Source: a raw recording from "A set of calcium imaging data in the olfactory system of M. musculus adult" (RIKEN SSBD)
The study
In vivo two-photon GCaMP imaging of the adult mouse olfactory system (sensory neuron cell bodies, their axon terminals in glomeruli, and mitral/tufted cell dendrites and cell bodies), comparing activity during nasal airflow and during odors at several dilutions.

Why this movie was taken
It is one trial (trial 2, field anterior1) of a series with repeated trials at airflow rates 100, 200 and 300 (probably mL/min), here 300. It shows mitral/tufted cell dendrites in olfactory bulb glomeruli; the GCaMP variant is not recorded. Both panels show the same 509 x 509 µm field (1.99 µm per pixel). Left: fluorescence in gray, lightly smoothed. Right: dF/F against the mean of 0-9 s, 4 µm blur: black no change, red +30%, yellow +80%, white +150% or more, blue -25%, cyan -50%. 104 frames, 0.429 s apart, 3-frame running mean, 0.0 to 44.2 s of a 45 s recording. Stimulus times are not recorded; onset near 13 s is only inferred from sampled trials of the series, and the end is unknown. No motion or bleaching correction; detector offset not subtracted. Sniffs are not resolved; fast flicker or banding may be aliasing.

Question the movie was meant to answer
Does mitral/tufted dendrite fluorescence change during nasal airflow at this rate and, if so, where, when and in which direction?

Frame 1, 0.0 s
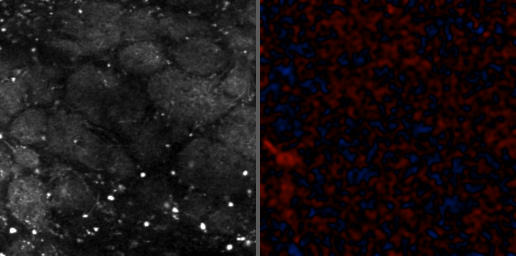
The field is the glomerular layer of the olfactory bulb, where mitral and tufted cells send their apical dendrites into round tangles of neuropil. The GCaMP-filled tufts appear as pale ovals, many about 60 to 150 µm across, separated by darker seams probably occupied by unlabelled periglomerular cells and glia. In the mouse bulb generally, each glomerulus collects axons from sensory neurons expressing one receptor type. Their glutamate depolarizes the tufts, calcium enters and GCaMP brightens, while periglomerular and short-axon cells can hold the tufts down through inhibition. Some sensory neurons also respond to mechanical pressure, thought to be the main source of breathing-locked activity in the bulb [PMC8007577], so airflow alone could excite some glomeruli and, through inhibition, suppress others. This trial tests that.

The tufts are now at rest, before the inferred onset. Resting brightness differs between glomeruli, which may reflect indicator expression, depth or resting calcium. Most dF/F is fine speckle unrelated to glomerular outlines, consistent with noise. The exception is a small glomerulus near the field's edge: it and a thin process leading to it sit roughly 10 to 15% above their baseline mean, with a weaker rise in the larger glomerulus beside it. That is probably spontaneous or breathing-linked dendritic activity; the tissue shows no measurable sideways shift, though a change of depth could still mimic it along so thin a process. The scattered bright puncta, which show no matching change, may be autofluorescent deposits.

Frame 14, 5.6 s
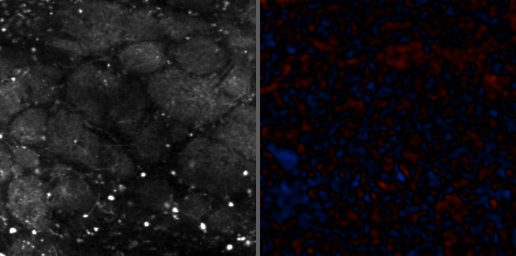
Before the inferred airflow onset, the tufts show weak, brief activity in individual glomeruli rather than a shared response. The small glomerulus and its process stay raised at 0.9 s, are near baseline by 1.7 s, and the glomerulus lies about 8% below its mean at 5.6 s. That dip need not be inhibition, because the baseline average includes its own early rise.

At 2.6 s a different oval glomerulus brightens across its whole profile, by a little under 10%, and has settled by 3.9 s. A thin branched process, probably a dendrite, then brightens by a similar amount at about 3.9 to 4.7 s. A small glomerulus at the opposite edge rises weakly at the same time, and at 5.6 s the oval's brighter neighbour is slightly up.

Changes that fill one glomerulus while adjacent ones stay flat argue against tissue movement as the main cause there, though not for the thin processes. Probably the mitral/tufted cells of a glomerulus, sharing input and coupled within the tuft, fire in spontaneous or breathing-driven bursts. Slow sampling could alias breathing, so the burst timing is uncertain. Any airflow response must exceed this background.

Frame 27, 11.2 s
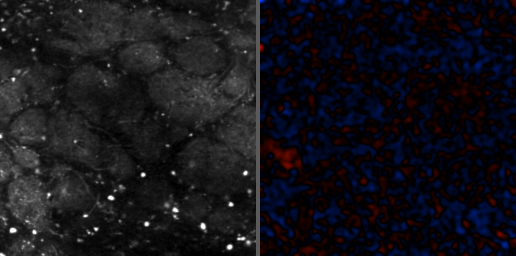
The mitral/tufted tufts are still active one glomerulus at a time, with no shared change that would mark an airflow response. The small glomerulus that was raised at the start and dipped at 5.6 s is near baseline at 10.3 s, then reaches roughly 10% above its mean by 11.2 s, while most of its neighbours stay within the noise. Because it has already been this active at rest, the new rise is probably another spontaneous or breathing-linked burst. An earlier-than-inferred airflow onset cannot be excluded, but nothing else in the field joins in.

Elsewhere, a small glomerulus at the opposite edge goes from slightly up at 5.6 s to slightly below baseline at 6.4 and 7.3 s. The oval that fired at 2.6 s is weakly low by 8.6 s and stays slightly so. Such dips could reflect periglomerular inhibition, but a baseline mean that includes a burst makes ordinary rest read as negative, so they are not evidence of suppression.

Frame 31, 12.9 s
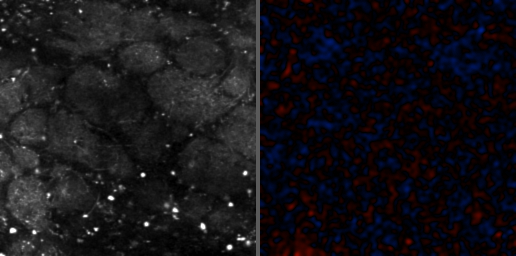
The mitral/tufted tufts return to rest just before the inferred onset, still with no shared response to airflow. The small glomerulus and its process hold roughly 5 to 12% above their mean until 11.6 s, are almost back by 12.0 s and lie slightly low at 12.4 s. With three frames averaged, so short a plateau and so abrupt a fall suggest that the underlying event was larger and briefer, perhaps one raw frame. A short burst of dendritic calcium entry could do this. The tissue does not measurably shift sideways here, but a momentary change of depth could still bring the process into focus, so the burst reading is less secure for it.

Two weaker changes persist. A thin process near the same edge stays raised by about 10% from about 12.0 s, either dendritic activity or a small drift, and a glomerulus cut by the adjacent edge is mildly up, most clearly at 12.9 s. The oval that fired at 2.6 s remains weakly low, as it was already. None exceeds the resting background convincingly enough to call an airflow response.

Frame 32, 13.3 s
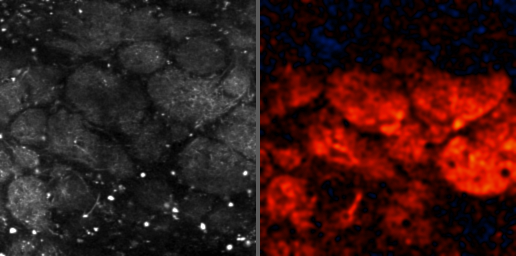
The mitral/tufted cells have switched from isolated bursts to a shared activation across many glomeruli, fitting airflow onset and probably synchronous sensory-neuron input. Within one frame, large tufts rise roughly 15 to 30% above baseline, beyond the resting activity and in many glomeruli at once. The running mean may dilute a larger raw rise.

The signal fills whole tufts and one thin dendrite-like process, while the seams and the bright puncta inside the largest responder stay flat. Calcium entry explains this better than movement or a brightness shift. Recruitment is selective: two rounded glomeruli lower in the scan, each beside active ones, barely change, perhaps because their receptor type is insensitive to airflow or its input is inhibited.

The unresponsive upper glomeruli are harder to judge. The active region begins along a nearly straight line, suggesting that a frame scanned from the top caught the onset partway through, so they may have been imaged too early. No new suppression stands out.

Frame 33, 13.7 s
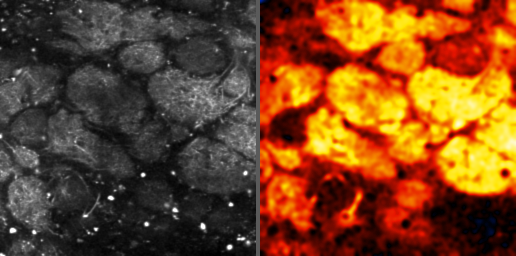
The mitral/tufted response now spans most glomeruli, and many whole tufts stand about 55 to 90% above baseline, bright enough to see in the raw fluorescence. Calcium entry driven by airflow-excited sensory axons remains the likeliest cause. Part of the apparent climb since 13.3 s comes from the running mean, so the true rise may have been nearly complete within one or two raw frames.

The upper glomeruli, flat a frame ago, have joined at up to about 75%, and the straight boundary is gone. This supports the scan-timing explanation and argues against real insensitivity there.

Selectivity persists. The two rounded non-responders stay within about 7% of baseline, although thin processes along the rim of one brighten to about 40%, probably dendrites passing by. A large upper glomerulus rises only about 25% beside far stronger neighbours; weak input or local inhibition could explain that, and scattered light from the neighbours may supply some of its signal. No tuft falls clearly below baseline, so airflow is causing no visible suppression yet.

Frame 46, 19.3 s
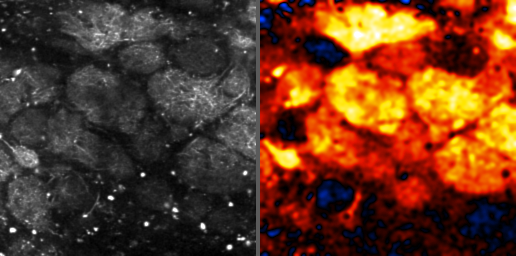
The mitral/tufted response peaks near 14.6 s, with several tufts reaching +150%, then splits into sustained excitation, decay and suppression. The large upper tuft and a small edge glomerulus with its tapering process remain strongly active through 19.3 s, both still above +100%, while the elongated central tuft falls to roughly +50% and the weak upper responder from about +75% nearly to baseline. Such different rates suggest glomerulus-specific adaptation or inhibition rather than indicator decay alone.

The lower rounded non-responder slips below baseline from 15.4 s, and its interior stays near −6% from about 17 s while processes along its rim remain raised. That contrast favours a real loss of calcium over movement. The loss is small, though the uncorrected detector offset shrinks every change. Periglomerular or short-axon cell inhibition could lower tonic dendritic calcium, but so could weaker tonic sensory drive; in odor imaging, suppressed mitral/tufted calcium almost always came with reduced glutamate input [PMC8059884]. A faint glomerulus in the lower corner falls alike. The other rounded non-responder rises to about +13% and returns to baseline, and dim neuropil beside the upper tuft goes from about +40% to −5%, perhaps as scattered light fades.

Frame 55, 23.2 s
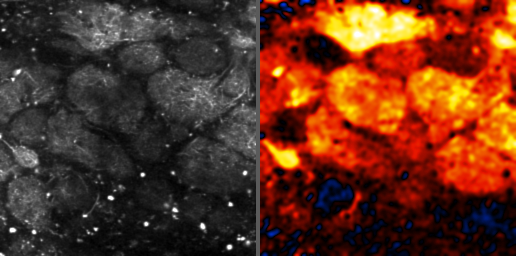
The mitral/tufted tufts hold their sustained response, probably because rhythmic sensory input continues to outweigh adaptation. The large upper tuft brightens to about +130% near 20.6 s, eases, then partly recovers by 23.2 s. The right-central tuft peaks about 21.5 s and the lower-right one about 21.9 to 22.3 s, while both are weaker at 20.6 and 23.2 s. The delay grows steadily down the scan, by about three quarters of a cycle per frame, and the slow beat has a period near 3 s. Together these fit a real rhythm of about 2 per second aliased by slow sampling, probably breathing-locked calcium activity, not a wave crossing the bulb. Much of the dimming at 23.2 s may therefore be this beat, since these tufts were almost as low at 20.6 s.

One change is steadier: a faint small glomerulus below the centre falls from about +30% to +16%, suggesting weak input or stronger adaptation.

The lower rounded non-responder stays near −5 to −8% beside its raised process, supporting persistent suppression. The dim neuropil below the upper tuft returns to baseline, so suppression there is less secure. Whether airflow persists remains unclear.

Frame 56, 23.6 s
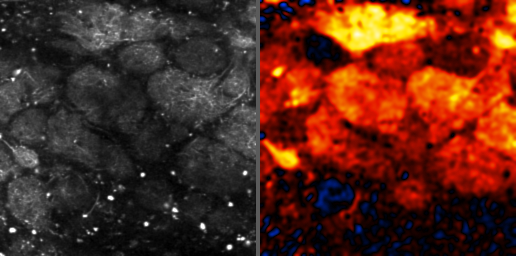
The mitral/tufted tufts lose calcium signal together over this interval. The large upper tuft and the small edge glomerulus lose most, about 20 percentage points each, and the central, right-central and lower-right tufts about 10 to 15, although the lower-right one loses the largest share of its signal. All stay well above baseline. Sensory drive may be weakening, but one step cannot separate that, or the end of airflow, from another trough of the aliased breathing rhythm. That the upper and lower tufts fall in the same frame, instead of one after another down the scan, leans toward a real loss of drive.

The faint small glomerulus below the centre does the opposite, edging up from about +16 to +19%. The upper of the two rounded non-responders also begins to rise, to about +9%, and the suppressed corner glomerulus returns to baseline. A uniform brightness loss would not do this, so release from inhibition or different input may be starting there. These steps are small beside the flicker.

The lower rounded non-responder is unchanged near −6%.

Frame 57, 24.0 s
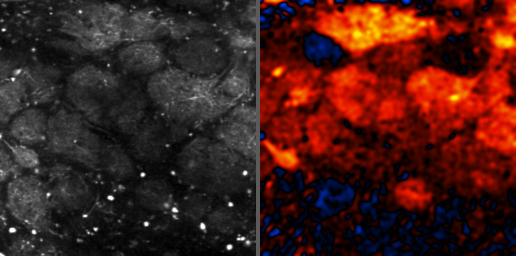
The mitral/tufted tufts are losing calcium across the field for a second consecutive step, which makes fading sensory drive, perhaps the end of airflow, more likely than before. A deep trough of the aliased breathing rhythm remains possible, though all rows now fall together. The large upper tuft drops to about +60%, the right-central and central tufts to about +35 and +20%, and the lower-right one to about +13%. The running mean would spread an abrupt loss of input over several frames, and indicator decay would slow it further. One compact spot in the right-central tuft stays bright, possibly a thicker dendrite clearing calcium more slowly.

Several glomeruli rise meanwhile. The faint small one below the centre reaches about +25%, the upper rounded non-responder doubles to about +18%, and the formerly suppressed corner glomerulus moves above baseline. Delayed input or release from inhibition as the main drive falls could explain this; a different breathing phase is less likely for all three.

Neuropil below the upper tuft now sits evenly near −6%, suggesting that suppression outlasts excitation, or that less scattered light hides it. The lower rounded non-responder stays low by a similar amount.

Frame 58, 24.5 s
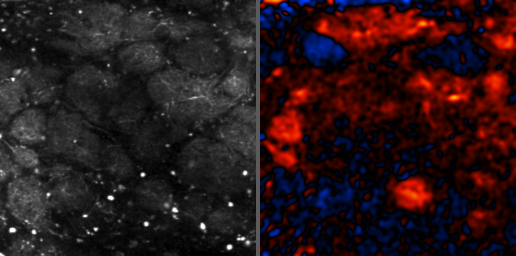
The mitral/tufted tufts have lost most of their shared calcium response, so sensory drive has probably stopped, most simply because airflow ended. The central and lower-right tufts fall to about +5%, the right-central one to about +15% and the large upper one to about +20%, a deeper loss than the earlier beat produced. Three consecutive large drops also match an abrupt loss spread by the running mean and indicator decay. Short bright streaks remain within the fading right-central tuft, supporting individual dendrites that clear calcium more slowly.

Some glomeruli continue the opposite way: the faint one below the centre climbs to about +33%, the rounded non-responder above the small edge glomerulus reaches about +26%, and the corner glomerulus, suppressed earlier, is about +12%. Delayed excitation or release from inhibition at offset could explain this.

The weak upper responder now dips to about −4%, and the dim neuropil below the upper tuft deepens to about −10%. Inhibition or reduced input outlasting the excitation is likely, though fading scattered light may simply unmask it.

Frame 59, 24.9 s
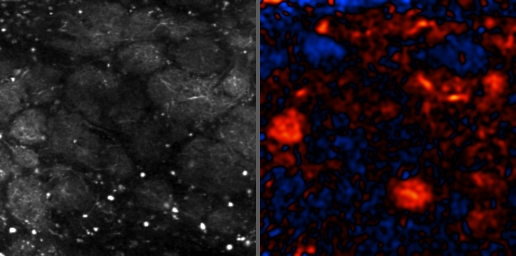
The mitral/tufted tufts now settle near rest one after another, which fits sensory drive having stopped, although the end of airflow is still not recorded. The large upper tuft falls to about +7%, the central tuft reaches baseline with slightly negative patches, and the small edge glomerulus with its process, among the most sustained responders, fades to about +12%. In the right-central tuft, thin streaks stay near +40% within neuropil at about +10%, so calcium there is probably held in individual dendrites.

The late glomeruli stay active: the rounded one above the small edge glomerulus rises to about +29%, the one below the centre holds near +34%, and the corner one stays just above +10%. Because they outlast the shared loss, an offset response or delayed input now looks likelier than a different breathing phase.

Suppression separates. The neuropil below the upper tuft stays near −10% and the weak upper responder near −6%, while the lower rounded non-responder breaks into weaker patches near −3%, perhaps as its inhibition lifts.

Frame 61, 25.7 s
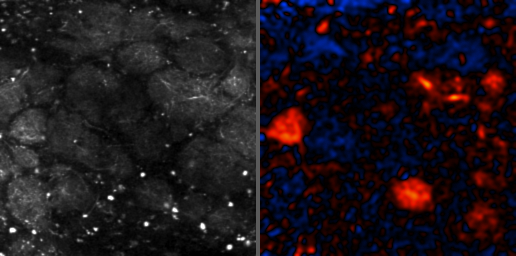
The mitral/tufted tufts that responded together are now close to rest, while a few late compartments stay active, so calcium is no longer following one common drive. The large upper tuft's remaining signal breaks up into noise by 25.7 s. The rounded glomerulus above the small edge glomerulus and the one below the centre hold near +30 to 35% without decaying. Sustained firing after the shared loss, from an offset response or release from inhibition, fits better than slow indicator decay.

The streaks in the right-central tuft also barely fade as the surrounding neuropil empties. My slow-clearance reading now looks weaker: continued calcium entry into a few dendrites, or a small shift along thin processes, is likelier. The tissue does sit about half a micrometre to one side of its baseline position here.

Suppression hardly changes. The neuropil below the upper tuft fragments slightly, from about −10 to −8%, while the weak upper responder stays near −5%. The lower rounded non-responder has returned to baseline, probably as its inhibition lifts. The elongated tuft beside the late rounded glomerulus dips to about −5%, perhaps from lateral inhibition or a post-response undershoot.

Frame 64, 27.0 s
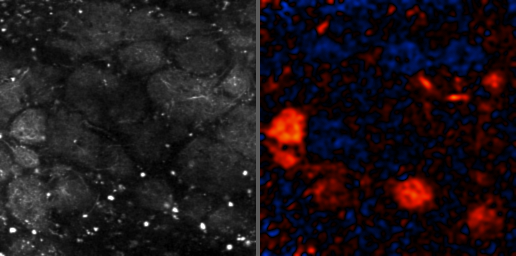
The mitral/tufted cells now show a second, local phase of activity while the shared response stays at rest. The small edge glomerulus that had faded climbs again over about 1.3 s, from about +5 to +26%. Slow calcium decay cannot produce such a rise, so its cells are probably being driven again, either by one of the bursts seen before airflow or by an offset response.

More tellingly, the lower rounded non-responder, held near −6% through the shared response, rises from baseline to about +11% across much of its interior. Rebound excitation as inhibition lifts is a good candidate, though delayed input would look alike. The corner glomerulus, also suppressed earlier, strengthens to about +18%, while the two late glomeruli hold at about +30 and +37%.

Suppression eases in the neuropil below the upper tuft, but persists near −6% in the weak upper responder and appears in the adjoining oval. Local inhibition, reduced input or a post-response undershoot could explain this.

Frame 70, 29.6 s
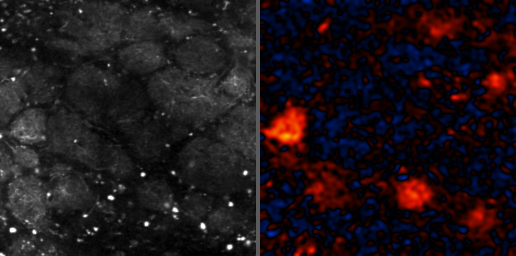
The mitral/tufted cells remain in their local late phase, with neighbouring glomeruli following separate time courses. The small edge glomerulus and its process peak together near 28.3 s, the glomerulus at about +45%, then fall to about +10% by 29.6 s. This completes a rise and fall of about 3 to 4 s, probably a burst of firing resembling its pre-airflow activity, though larger and longer. The rounded glomerulus just above holds a steady plateau near +35 to 40% throughout, so they probably have separate inputs. The glomerulus below the centre and the former non-responder barely change; sustained positive activity in the latter makes a brief rebound less likely than prolonged disinhibition or delayed input.

A new diffuse patch in the upper neuropil emerges near 28.3 s and reaches about +17%, perhaps another late response, and a small glomerulus beside the right-central tuft climbs from about +14 to +21%. Suppression weakens in the upper ovals and in the neuropil below the upper tuft, consistent with fading inhibition. The right-central streaks fade to roughly half, fitting prolonged dendritic activity that is ending, though a reversing tissue shift remains possible.

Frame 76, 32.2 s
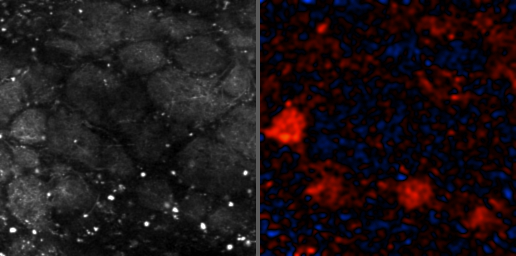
The mitral/tufted cells' late activity is winding down one glomerulus at a time, with no new shared drive. A small glomerulus near the edge, beside the right-central tuft, stands at about +20% at 29.6 to 30.0 s, then falls to baseline by 31.3 s while its neighbours barely move, probably a local burst ending. The late rounded glomerulus declines slowly from about +37 to +26%, and the one below the centre eases from about +30 to +20%. Such slow loss suggests waning late firing rather than indicator decay alone. The former non-responder stays near +12 to 15%, favouring prolonged disinhibition or delayed input.

The right-central streaks brighten slightly again near 31 s before dimming. Renewed dendritic activity could explain this, but a thin curved process at the nearby edge brightens too, and the tissue sits about half a micrometre off its baseline position just then, so a small shift is plausible.

Suppression in the upper ovals is now only about −3% and patchy, and the neuropil below the upper tuft has crossed to about +5%, consistent with inhibition fading.

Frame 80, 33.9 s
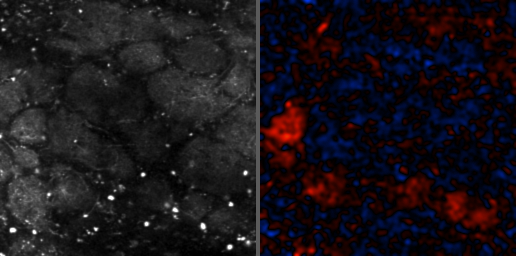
The mitral/tufted cells still fire glomerulus by glomerulus, with activity passing unevenly among late compartments rather than simply running down. The glomerulus below the centre, active since airflow's probable end, fades from about +20 to +10% over roughly 1.7 s, and the late rounded glomerulus from about +26 to +19%, while a small neighbour beside the lower-corner glomerulus goes from barely raised to about +15%. The corner glomerulus stays active near +12%, so the newcomer probably has its own late input, a spontaneous burst or release from inhibition. A bright punctum beside the fading glomerulus keeps the same paired gain and loss, a sign of a small but steady tissue offset, so movement probably explains neither change.

The small edge glomerulus rises again from 33.5 s to about +12%, resembling the start of another of its recurrent bursts. The right-central streaks fade.

Tufts in the centre, including former strong responders, lie only about 2 to 4% below baseline. Post-response undershoot or inhibition could explain this, but so could uncorrected bleaching.

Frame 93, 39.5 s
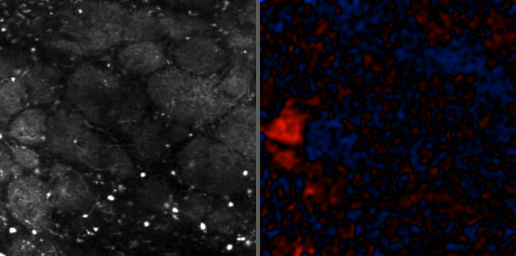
The mitral/tufted cells' late activity is ending in the lower glomeruli, while the late rounded glomerulus remains active. The small newcomer beside the lower-corner glomerulus is back near baseline by 34.8 s, so it was a brief burst, and the corner glomerulus follows by 36.9 s. The glomerulus below the centre recovers to about +16% at 35.6 s, then falls to baseline by about 38.6 s. Its firing probably waxes and wanes before stopping.

The former non-responder weakens gradually, from about +9 to +4%, as if prolonged disinhibition or delayed input were ending. The late rounded glomerulus sinks from about +20 to +14% by 38.6 s, then rises back to +20%, which needs continuing input or firing. The small edge glomerulus fades by 36.9 s and climbs again to about +14% at 39.5 s, another recurrent burst.

The elongated tuft beside them dips by about 2% as that burst returns, too little to support lateral inhibition. The weak upper responder stays near −5%, either lasting suppression or uncorrected drift, while the once-suppressed neuropil below the upper tuft stays slightly raised until about 38 s.

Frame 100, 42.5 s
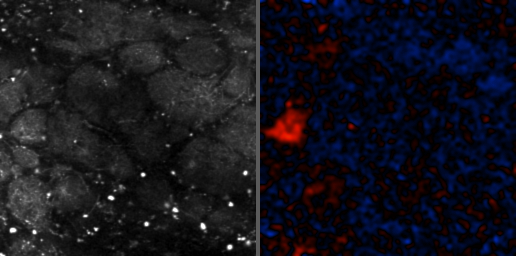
The mitral/tufted cells are mostly at rest, with a few glomeruli still active independently. The late rounded glomerulus strengthens from about +20 to +29% by 41.2 to 41.6 s, then eases to +20% at 42.5 s, so it is probably still receiving excitation; passive calcium decay could not raise it. The small edge glomerulus just below loses its burst by 40.3 s, again suggesting separate input.

The glomerulus below the centre had not stopped for good, as I implied: it and a faint neighbour rise weakly, to about +7 to 9% near 41 s, and are back near baseline by 42.1 s. The former non-responder reaches about +8%, then retreats to a patchy rim.

The elongated tuft beside the edge glomerulus recovers as that burst ends, but is low again by 42.1 s without another burst, weakening the lateral-inhibition reading. From 42 s most of the field sits 1 to 3% below baseline. The tufts keep their sharpness and the tissue barely shifts, so slow bleaching or a small brightness loss explains this widespread dip more simply than inhibition or a change of focus.

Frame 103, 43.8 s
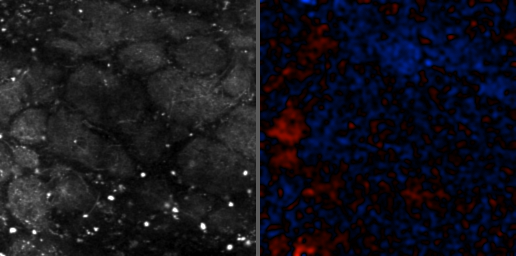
The mitral/tufted cells end the recording much as they have since airflow probably stopped, with a few glomeruli active independently and no shared drive. The late rounded glomerulus weakens steadily from about +20 to +10%, so its excitation is probably waning. The small edge glomerulus just below moves the opposite way, reaching about +10% by 43.3 s and largely holding it. This resembles another of its recurrent bursts, roughly 4 s after the last, though it is weak and slow sampling makes the interval uncertain. Opposite changes in adjacent tufts again point to separate inputs.

The glomerulus below the centre rises faintly once more, to about +6%, probably residual or spontaneous firing, while the lower-corner glomerulus stays at baseline.

Among the upper ovals, the dip eases slightly in one and deepens from about −5 to −8% in its neighbour, filling that tuft. Local inhibition or reduced input may therefore contribute there, although the mild field-wide dip persists and still fits bleaching.

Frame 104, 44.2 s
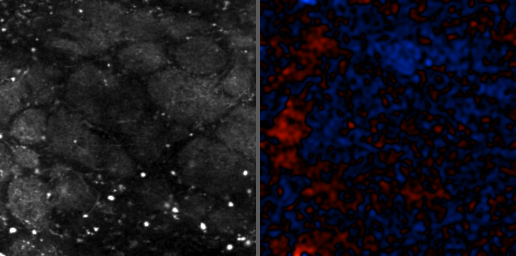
The mitral/tufted cells change little in this last step, so the recording ends with the tufts that responded together at rest and a few glomeruli still weakly active on their own. The late rounded glomerulus stops weakening and holds near +10%, so its excitation has probably not ended. The small edge glomerulus below it also stays near +10%, and the diffuse patch of upper neuropil is mildly up, by no more than the flicker between frames. A dip near −10% still fills one upper oval while adjoining tissue is patchier, which suits local inhibition or reduced input, though bleaching may add to it.

Across the trial, dendritic calcium did change around the inferred airflow: many glomeruli rose together from about 13.3 s, a few fell slightly, and the shared rise was gone by about 25 s. Sensory drive shaped by local inhibition probably explains this. This trial alone, without recorded stimulus times, cannot separate airflow's end from adaptation, or late responses from spontaneous bursts.

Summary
Mitral and tufted cells receive sensory-axon glutamate through dendritic tufts in glomeruli, generally one receptor type each, while local interneurons can inhibit them. Calcium entry reports the balance. Until about 12.9 s, tufts were mostly quiet, with weak bursts (about 10%) in single glomeruli. Many then activated together at 13.3 s, spanned most glomeruli by 13.7 s and peaked near 14.6 s, several at +150% or more, probably through synchronous sensory input. Some tufts held their response while others decayed, all fluctuating in a scan-ordered beat that fits a rhythm near 2 per second, probably breathing. One lower rounded glomerulus and a corner one fell to about −6%, through inhibition or reduced glutamate input, which accompanied most mitral/tufted suppression in odor imaging [PMC8059884]. The shared response collapsed between 23.6 and 25 s, most simply because airflow ended, with the running mean stretching the fall. A few glomeruli then became active late and one burst repeatedly. Most tufts ended at rest or slightly below baseline, perhaps partly from bleaching.

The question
Largely answered. Dendritic fluorescence clearly changes around the inferred airflow. Where: in most glomeruli, unequally, with two rounded ones near baseline at 13.7 s. When: a rise at 13.3 to 13.7 s, a peak near 14.6 s and loss of the shared response by about 25 s. Direction: mainly up, and slightly down in a few places, notably the lower rounded glomerulus from 15.4 s and upper neuropil (−10%) at 24.5 s. The 0.0, 13.7 and 24.5 s frames show this best; 32.2 and 44.2 s show the local aftermath. Three other trials at this rate repeat the same onset, loss and spatial pattern, so a timed stimulus rather than spontaneous activity drives it, probably ending near 23.5 s. In the one trial I compared at rate 100, the onset and first peak match but most tufts fade within a few seconds, and what remains is lost near 24 s too. That suggests adaptation depends on rate and is separate from the stimulus's end, but one trial is too few to compare rates. Stimulus times remain unrecorded.

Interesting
1. Glomeruli spared or suppressed during airflow became active as it ended: the upper rounded one from about 23.6 s (to +35 to 40%), the corner one from 24 s (to about +20%) and the lower rounded one from about 26.5 s (to +10 to 15%). The glomerulus below the centre, excited and then fading, rose again alongside them. All four late rises recur at similar times in the other three trials at this rate, so they are tied to the stimulus's end and not chance bursts. Release from inhibition, delayed input or an offset response could explain this. I am confident of the pattern, not the cause. Vary airflow duration with logged times, image sensory axons and block GABA receptors.

2. The small edge glomerulus and its process rose repeatedly, before airflow and again near 28, 34 to 36, 39.5 and 43.5 s. Other trials show similar late bursts at different times, so intrinsic bursting or breathing-linked input is likelier than a timed offset response. I am fairly sure of the recurrence, not its rhythm. Image faster with respiration recorded, then block glutamate receptors.

3. Streaks in the right-central tuft outlasted its neuropil from 24.5 s, perhaps because a few dendrites stay active independently. They recur in the other trials at this rate, which makes an accidental shift unlikely, but a repeatable half-micrometre displacement could still mimic this. Confidence is modest. Use a calcium-insensitive second fluorophore, sparse labelling and fast volume imaging.

